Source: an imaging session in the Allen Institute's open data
# A few interneurons follow the grating, the rest echo it, and both follow the mouse

In this patch of mouse visual cortex, a flashed grating strongly excites only one inhibitory neuron in twelve while it is on the screen. Those few lie deep, and over an hour their response rises faster. The others sit at a low level and ripple together at about four beats a second. Most seem to signal when the grating changes, but that signal all but vanishes when the mouse keeps its body still. Near the surface, one group climbs when the animal stops working for water. And when the flashes finally end, nearly half of all the cells sustain more activity than in any equally long stretch of the task.

The picture is of inhibition graded by depth. Deep cells respond most to both the grating and the body's movements, while superficial cells more often rise in idleness. It comes from one session in one mouse, at an early stage of training.

## The circuit and the experiment

Cortical inhibitory neurons inhibit one another as well as their excitatory neighbours. Parvalbumin cells track local activity and restrain cell bodies. Somatostatin cells inhibit dendrites and other interneurons. VIP cells inhibit somatostatin cells and are inhibited in return. Layer 1 has its own interneurons, which act on the tips of pyramidal dendrites. In this mouse the calcium indicator jGCaMP8s was targeted to all inhibitory classes at once, so every assignment of a cell type below is a guess.

The recording covers 818 cell bodies in primary visual cortex, in eight planes from 48 to 322 µm deep, roughly layer 1 to the top of layer 4. Activity is given as ΔF/F, the percentage change in fluorescence from a cell's baseline.

For an hour, a grating appeared for 250 ms every 750 ms, with grey in between. Its orientation turned by 90 degrees on 257 of the 4,805 flashes, and a prompt lick then earned water. This is the training stage that introduces the grey gaps, so the mouse must compare each grating with one that has already gone.

The mouse had the idea but worked in fits. It earned water on 64 of 238 changes, and 19 further changes brought free water. If it had licked 3 to 12 seconds earlier, it licked after 49% of changes and 16% of repeats. After longer gaps those figures fell to 6% and 1%. It almost never ran, exceeding 5 cm/s for less than 1% of the time. Instead it shifted its feet, rocking the wheel by about a centimetre, and these small movements mattered a great deal.

## A deep minority follows the grating

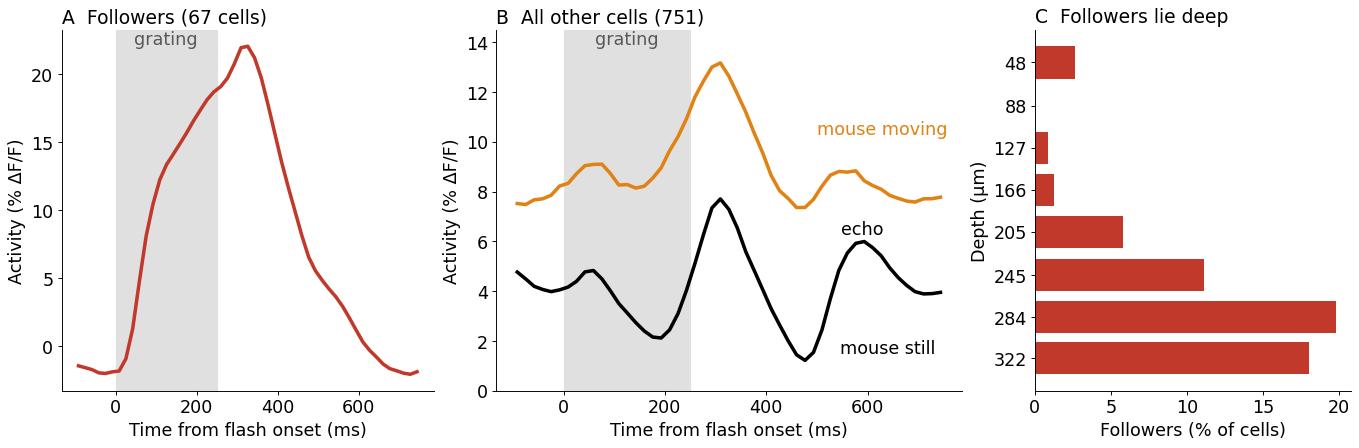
Sixty-seven cells, 8% of the total, rose by more than 5% ΔF/F within the first 200 ms of a repeated flash. Call them followers. They began to rise about 35 ms after the grating appeared, averaged 15% ΔF/F between 100 and 200 ms, and kept climbing until just after it went off. The median among the other 751 cells was slightly below zero. The cutoff is arbitrary, but membership was stable: of 66 cells that passed it on half the trials, 65 passed on the other half.

Followers made up 19% of cells in the two deepest planes and 1% in the upper four, where only 4 of 370 cells qualified. Their orientation tuning was weak, but it leaned one way. Thirty-six significantly preferred the gratings at 0° and 180°, and only three preferred the perpendicular pair.

Somatostatin cells are the likeliest identity. In other work they favour high-contrast gratings, which suppress VIP cells (Millman et al., 2020, eLife). Some followers could be parvalbumin cells.

## The majority rings, with an echo in the grey

The other cells were far from indifferent to the flashes. Together they made a small peak about 50 ms after onset, dipped while the grating was still on, and made their largest peak at 310 ms. That peak exceeded 5% ΔF/F in about 145 of them, three quarters of which lay in the three deepest planes. They dipped again at 475 ms and rose a third time at 580 ms. Three beats per flash make a rhythm of about 4 Hz.

The first two beats fall just after the grating appears and disappears. The third is an echo, arriving a third of a second after anything last happened on the screen. It was significant in 81% of these cells, and in 62% even after subtracting the entire glow of the surrounding tissue, which carried the same rhythm.

Accidents of the display show what sets the timing. A few hundred flashes were one video frame too short or too long. The dip before the echo came at 452 ms after short flashes and 492 ms after long ones, so it is triggered by the grating's disappearance.

Stillness favoured the echo. From trough to peak it measured 4.7% ΔF/F when the mouse was still and 1.5% when it was moving, although movement raised overall activity.

Familiar stimuli are known to evoke oscillations near 5 Hz in mouse visual cortex (Gao et al., 2021, Journal of Neuroscience), and a 3–5 Hz rhythm has been tied to the loop between cortex and thalamus (Nestvogel and McCormick, 2022, Neuron). Here each edge of the flash probably starts a cycle of excitation, silence and rebound. Because the flash lasts about one cycle, the rebound from its onset would coincide with the response to its offset, which would explain the large middle beat. With the next flash always so close, a single rebound cannot be told apart from a sustained oscillation.

## The widespread change signal comes with a twitch

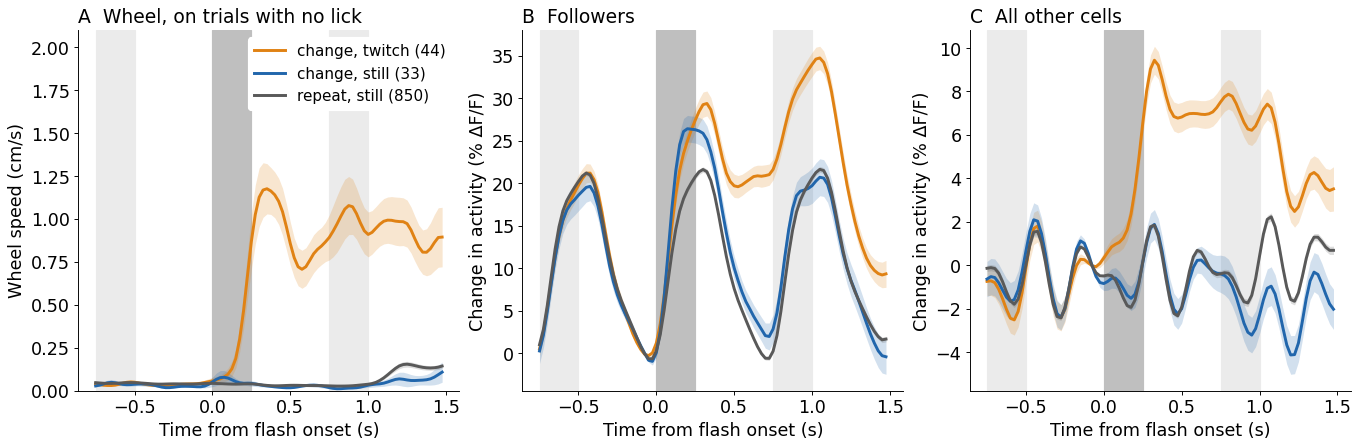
Over all changes, 494 cells, or 60%, responded more to the new orientation than to the preceding repeats. That looks like a broad inhibitory signal of surprise. But the mouse often reacted to changes that it did not report. Among changes that found it still and drew no lick, 44 of 80 were followed by a twitch of the wheel, typically after 250 ms. Only 17% of comparable repeats were.

On 33 changes the mouse stayed entirely still, and the majority as a whole then showed no change signal. Their peak response was 1.1% ΔF/F to a change and 1.1% to a repeat. With a twitch, the response to a change was 8.2%. Only in the deepest plane did a clear signal survive stillness, at about 3% ΔF/F. The still changes revealed 10 to 20 change-preferring cells, whereas equally few twitch trials revealed several hundred.

The followers behaved differently. In the motionless mouse their early response was 23% ΔF/F to a change and 16% to a repeat. By the next flash the advantage had gone, and further repeats brought no further decline. Their adaptation over seconds is therefore essentially complete after one presentation.

The two directions of change were not alike. The mouse twitched after 79% of changes to 90° or 270°, but only 39% of changes to the followers' preferred orientation, which supplied four in five still changes. Both results held within that orientation: the majority gave 0.7% ΔF/F without a twitch and 6.8% with one, while followers gave 25% to a still change and 18% to a repeat. Still changes in the other direction were too few to judge.

There seem to be two change signals. The followers' signal is visual, and probably arises because a new orientation recruits excitatory inputs that have not adapted. The majority's signal goes with the animal's reaction. It is not simply a copy of wheel speed: repeats followed by a twitch gave only 4.2%, and allowing for the wheel's detailed motion removed only half of the change effect. A burst of arousal that drives both cortex and body would fit. So would a cortical response that helps to provoke the twitch.

## Interneurons rise with the body, ahead of the tongue

Small movements were the most widely shared excitatory influence. Across 261 movements that began from rest, away from any change, 86% of cells rose and 6% fell; 68% still rose after subtracting the entire surrounding glow. Movements without licking recruited nearly as many. The mean rise was 10% ΔF/F in the lower four planes and 4% in the upper four. Among followers it was 15%, as much as a grating gave them and about twice the rise in other cells.

Before 289 bouts of licking unrelated to a change, 72% of cells were already elevated before the tongue touched the spout. The population began to rise 0.55 s before contact. This might pass for a plan to lick, except that the wheel also began to move 0.55 s before contact.

For most of these cells, then, activity before the lick accompanies a movement already under way. Locomotion is known to excite all three major interneuron classes during visual stimulation (Pakan et al., 2016, eLife). Here a shift of posture was enough. Neuromodulatory input and signals from motor areas are both plausible sources.

## Superficial cells climb when the mouse stops working

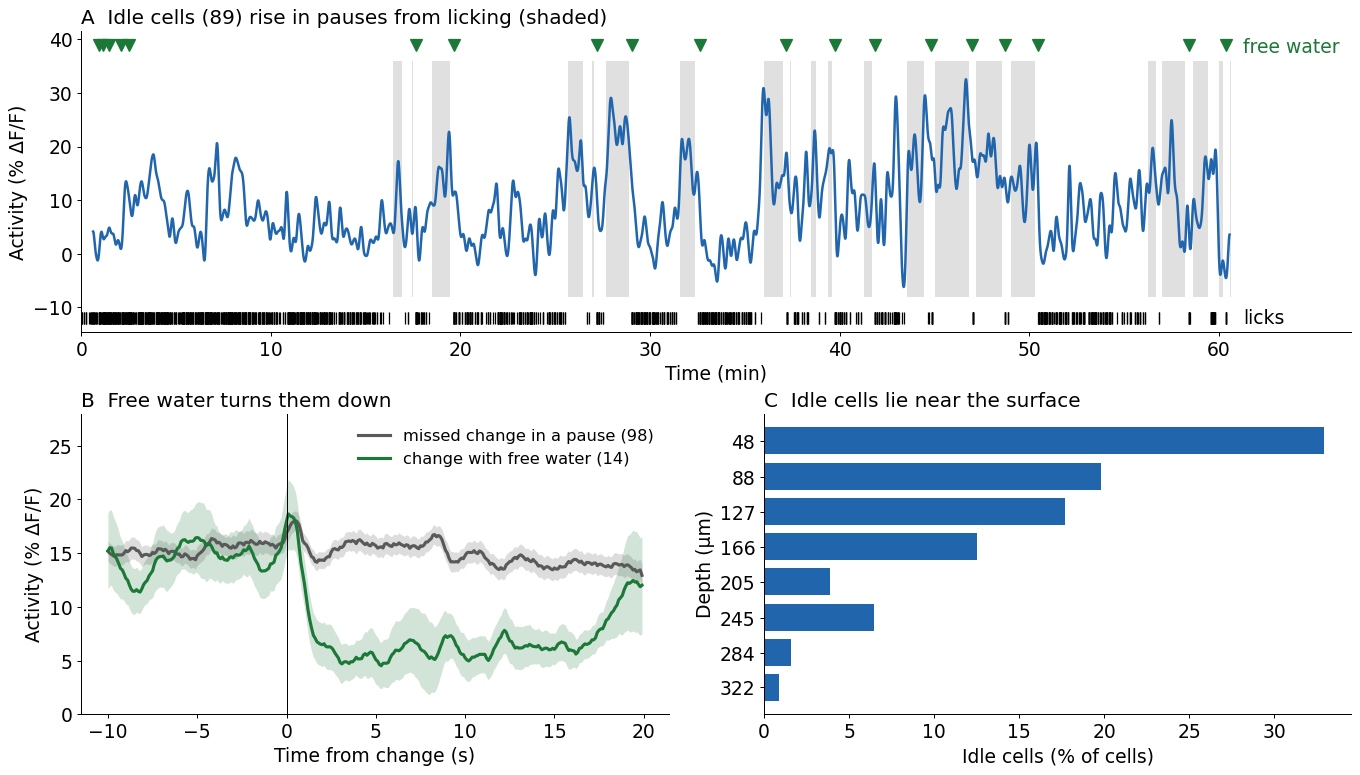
A quarter of the session lay in pauses, more than 10 seconds from any lick. Comparing only moments when the wheel was still, 228 cells were more active in pauses than in working periods, and a few dozen were less active. In 89 cells the increase exceeded 5% ΔF/F. Call these idle cells. Their distribution mirrored that of the followers: 33% of cells at 48 µm, 18% at 127 µm and 1% at 322 µm.

Idle cells averaged 5% ΔF/F just after a lick, 12% after 8 to 16 seconds without one, and 16% after more than half a minute. Of cells picked this way in either half of the session, at least 94% kept their preference in the other half. The rise in their cell bodies was about seven times that in the surrounding tissue.

After the first few minutes, free water arrived 14 times, following runs of missed changes, and always set the mouse licking. Idle cells fell from 15% to 6% ΔF/F, dropping on 12 of the 14 occasions, and on average stayed down for about 15 seconds. Missed changes without water left them at 15%. Spontaneous licking also turned down 72 of the 89. Curiously, in the second before a movement that led to licking, they crept up by about 2% ΔF/F more than at matched still moments.

Licking was not needed, however. A small movement without a lick briefly excited idle cells and then lowered them from 14% to 10% ΔF/F, about as effectively as one with a lick. The mouse fidgeted less in pauses, and allowing for its movements over the preceding 12 seconds halved the cells' rise. Part of their climb may be recovery from an inhibition that follows each movement.

It is tempting to think that these cells shut the cortex off from the task, but the evidence does not support it. Their activity before a change ranked a miss above a hit 73% of the time, yet time since the last lick did better, at 79%, and the cells added almost nothing to a prediction from behaviour. Orientation could be read from the whole population on about 99% of held-out flashes, in pauses as well as at work. Even in pauses, the mouse twitched after 54% of changes and 14% of repeats. It was still reacting to changes that it had stopped reporting.

Some superficial subtypes, including one kind of neurogliaform cell, are known to fire most in quiet, synchronized states (Bugeon et al., 2022, Nature). They are reasonable candidates. However, idle cells rose to about 30% ΔF/F during the mouse's few short walks, as the rest of the majority did, so they do not simply signal drowsiness.

## Followers rise faster over the hour

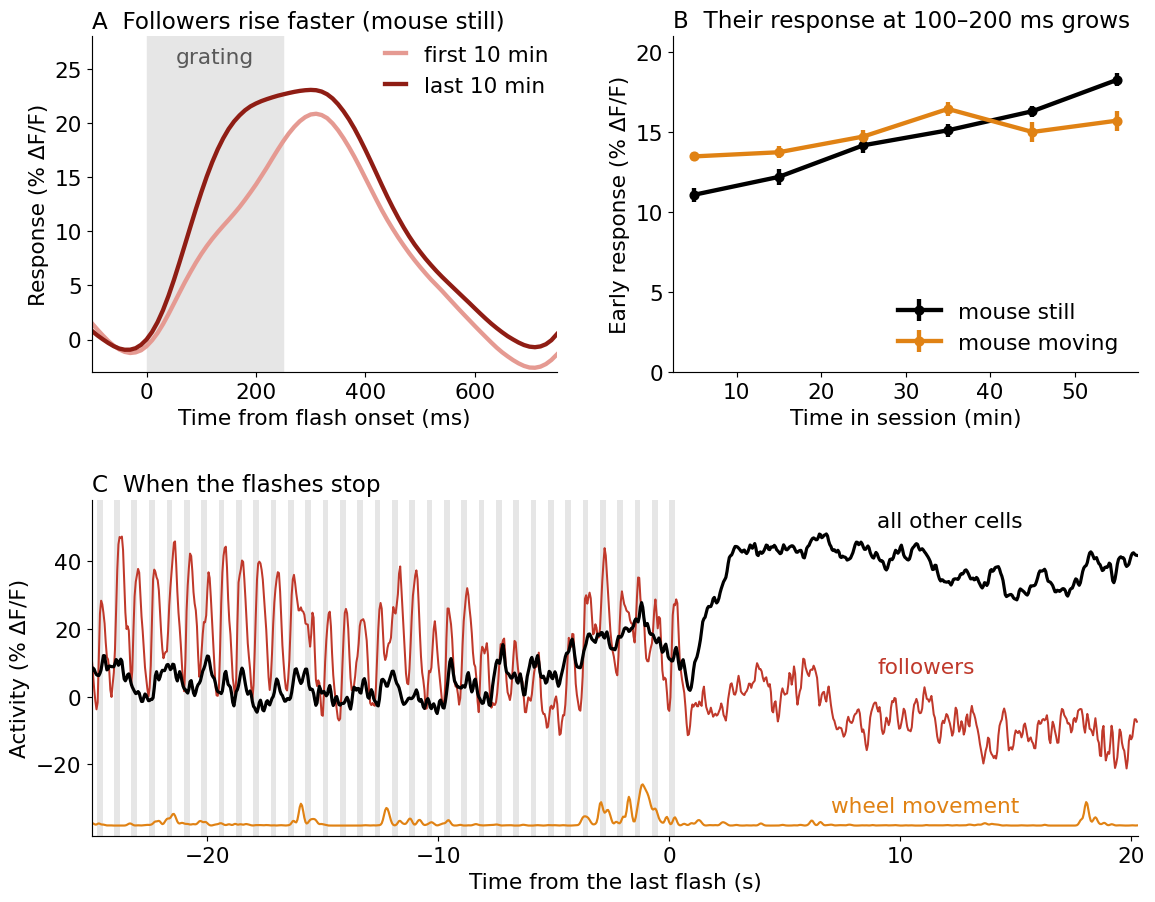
Thousands of repetitions did not tire the followers. In the still mouse, their response at 100 to 200 ms grew steadily from 11% ΔF/F in the first ten minutes to 18% in the last ten, and 60 of the 67 cells increased. The peak grew far less, from 21% to 23%. The response mainly became steeper, reaching half height at about 90 ms instead of 140 ms. During movement the early response started higher and grew only from 14% to 16%.

The growth was just as large within working periods alone, so the later pauses do not explain it. It also held for cells chosen from the first ten minutes only. The focal planes drifted by no more than 3 µm, and the followers' average brightness above their surroundings barely changed. The other cells, unexpectedly, brightened by about a third, at every depth. ΔF/F hides such slow shifts, and this one could reflect either rising background firing or a change in fluorescence unrelated to firing.

Somatostatin cells are known to become more active as a grating grows familiar over days, while parvalbumin cells disengage (Hayden et al., 2021, Journal of Neuroscience). The followers may be showing a within-session version of that process. A slow change in satiety or arousal could produce the same curve, and one session cannot separate the two.

## When the flashes stop, the majority surges

The largest sustained response of the session came after the last flash. About 0.3 s after the next grating should have appeared, the majority began to climb. They reached a plateau within three seconds of the last flash and stayed high for the rest of the 20 seconds recorded. Their mean went from 8% to 39% ΔF/F, while the followers fell from 12% to −5%. For 45% of all cells, this was more activity than in any equally long stretch of the task. The mouse did not lick and barely moved, although it had shuffled just beforehand.

In 152 cells the rise exceeded 50% ΔF/F. These were commonest at 127 µm, where they made up 35% of cells. The ending happened only once. In the grey before the first flash, 84% of the same cells were more active than in the following minutes, but the effect was much smaller and the mouse was moving twice as much. They also reached half their final level during walks, with the flashes still running, so arousal at the ending may have contributed.

VIP cells in this task are known to be suppressed by familiar images and to ramp up when one is omitted (Garrett et al., 2020, eLife). The cells that surged most probably include them. Their small responses to individual flashes might then conceal a large, continuous suppression by the train of flashes.

The followers are an obvious suspect for that suppression, and their shared orientation bias offers a test. In the still mouse, their preferred orientation raised their mean level from −1% to 7% ΔF/F. It lowered the majority from 5% to 3%, and the idle cells from 16% to 8%. With orientation, time and movement accounted for, followers and idle cells still varied in opposite directions from flash to flash, with a correlation of −0.44. In auditory cortex, somatostatin-expressing Martinotti cells are known to control the sensory responses of layer 1 interneurons (Abs et al., 2018, Neuron).

Two observations go against a simple version of this idea. Followers and the majority as a whole were almost uncorrelated from flash to flash, at −0.05. And while the followers' early response grew by two thirds over the hour, the majority's dip during each flash did not deepen. Direct inhibition by followers is most plausible for the superficial idle cells. The rest may also be losing excitation from their pyramidal neighbours.

## What remains open

In this session a deep minority of interneurons carried the strong response to the grating and the clearest change signal independent of movement. The rest shared a rhythm set by the flashes, and small movements recruited both groups. Duplicate cells are not a likely explanation: cells lying directly above one another were typically no more alike than other nearby pairs. Brain motion could contribute to the movement responses, although it would hardly explain opposite changes in different cells while the wheel was still.

No pupil or face measurements were available, so "still" means only that the wheel was still, and arousal is inferred. Nothing here demonstrates a synaptic connection. The most testable guess is that the followers are somatostatin cells that inhibit the superficial idle cells, and molecular identification of these same neurons would be the first check.

